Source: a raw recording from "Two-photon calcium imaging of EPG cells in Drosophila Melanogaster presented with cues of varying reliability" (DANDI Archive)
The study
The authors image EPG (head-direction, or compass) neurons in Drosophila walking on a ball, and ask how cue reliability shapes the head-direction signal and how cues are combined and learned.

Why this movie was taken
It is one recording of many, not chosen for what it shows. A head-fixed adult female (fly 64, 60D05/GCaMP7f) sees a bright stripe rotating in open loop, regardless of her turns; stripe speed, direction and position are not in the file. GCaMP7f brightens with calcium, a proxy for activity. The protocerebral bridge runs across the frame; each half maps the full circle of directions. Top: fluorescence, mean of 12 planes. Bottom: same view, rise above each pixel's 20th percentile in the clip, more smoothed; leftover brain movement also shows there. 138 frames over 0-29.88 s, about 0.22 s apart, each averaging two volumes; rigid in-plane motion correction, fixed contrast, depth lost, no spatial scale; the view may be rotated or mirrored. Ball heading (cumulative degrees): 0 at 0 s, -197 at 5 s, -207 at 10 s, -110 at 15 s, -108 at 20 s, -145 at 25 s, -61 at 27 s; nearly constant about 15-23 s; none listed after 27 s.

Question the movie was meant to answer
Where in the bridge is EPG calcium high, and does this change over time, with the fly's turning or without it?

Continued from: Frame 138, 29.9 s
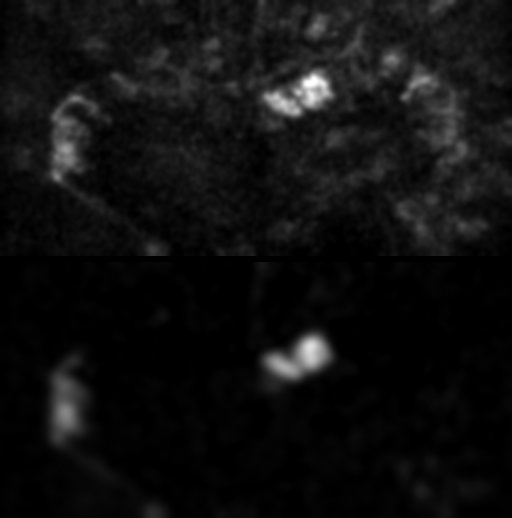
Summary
EPG neurons keep a running estimate of heading as one activity bump on the ellipsoid-body ring, copied into both halves of the bridge. In other work, recurrent excitation and broad inhibition sustain the bump, PEN neurons shift it with turning [PMC5440168], and ring neurons tie it to visual cues. Here both copies moved together, mostly one way. From midway along one half, the bump crept outward by 65-90° to 5.5 s, slipped back slightly at 5.9-7.4 s, and crossed the map's cut at about 8.5-10.9 s. It advanced from 15.0 to 20.3 s apart from a brief flicker back near 19 s, weakened and slid back at 20.9-22.9 s, recovered from 23.1 s and crossed the cut again at 25.5-27.7 s. Altogether it covered about 1.7 circuits (roughly 615°), a mean of about 20° per second. Matching positions recur 17-19 s apart (0.2 and 17.9 s; 7.2 and 25.1 s; 11.8 and 29.2 s), so the backward slide left no obvious lasting lag.

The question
Partly answered. EPG calcium is high in two to four adjoining glomeruli in each half, sometimes split between opposite ends while crossing the cut, and this pattern moves. It moves without turning: from 15 to 20 s the bump advances by about 95-100°, roughly two glomeruli, while heading changes by 2°, and from 8 to 11 s it advances by about 115° while heading stays within 9°. The backward slide also occurs with heading unchanged. Turning does not set the direction: the bump advances during -197° (0-5 s), +98° (11-14 s), -37° (23-25 s) and +84° (25-27 s), and second by second its speed shows no clear relation to ball turning. In two other flies of this dataset under open-loop stripes, activity repeats regularly, about every 2.0 and 3.9 s, despite varied turning; a third repeats only tentatively, at about 17 s. This suggests an outside pacemaker, most likely the stripe, but stripe position is missing, so drift is not excluded and a contribution from turning cannot be measured.

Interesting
1. The bump's speed is uneven in a similar way on both circuits. It averages only about 9-10° per second around the opening position and just beyond (0-7.5 and 18-24.5 s), with holds and backward slips, and about 35-40° per second across the cut (7.5-12.5 and 25-30 s). Stripe position may map unevenly onto the bump, recurrent excitation may resist visual drive until neighbouring EPGs tip over, or dim, unevenly spaced glomeruli may distort the estimate. I am fairly sure of the pattern, less of the cause. Test: align bump phase with recorded stripe position, across stripe speeds and contrasts, and check whether holds and hops occur at fixed stripe positions.

2. The bump weakens and slides back while the fly is still, then strengthens and advances within about a second of the fly turning again. Movement-linked EPG activity might stabilise coupling to the stripe, or the stripe might have changed. I am fairly sure of the slide and unsure of the link. Test: relate bump strength and slip to walking and stripe traces over many trials, and silence PENs.

3. The second copy is usually weaker, including when the ball is still. In other work EPG activity did not differ between bridge halves with turn direction [PMC5440168], so uneven sampling in depth or expression is more likely than a turning imbalance. At 10-11 s its outermost glomerulus was as bright as its partner, so the difference depends on which glomeruli are active. I am sure of the difference, not that it is biological. Test: volumetric imaging with a calcium-insensitive marker, comparing both turn directions.

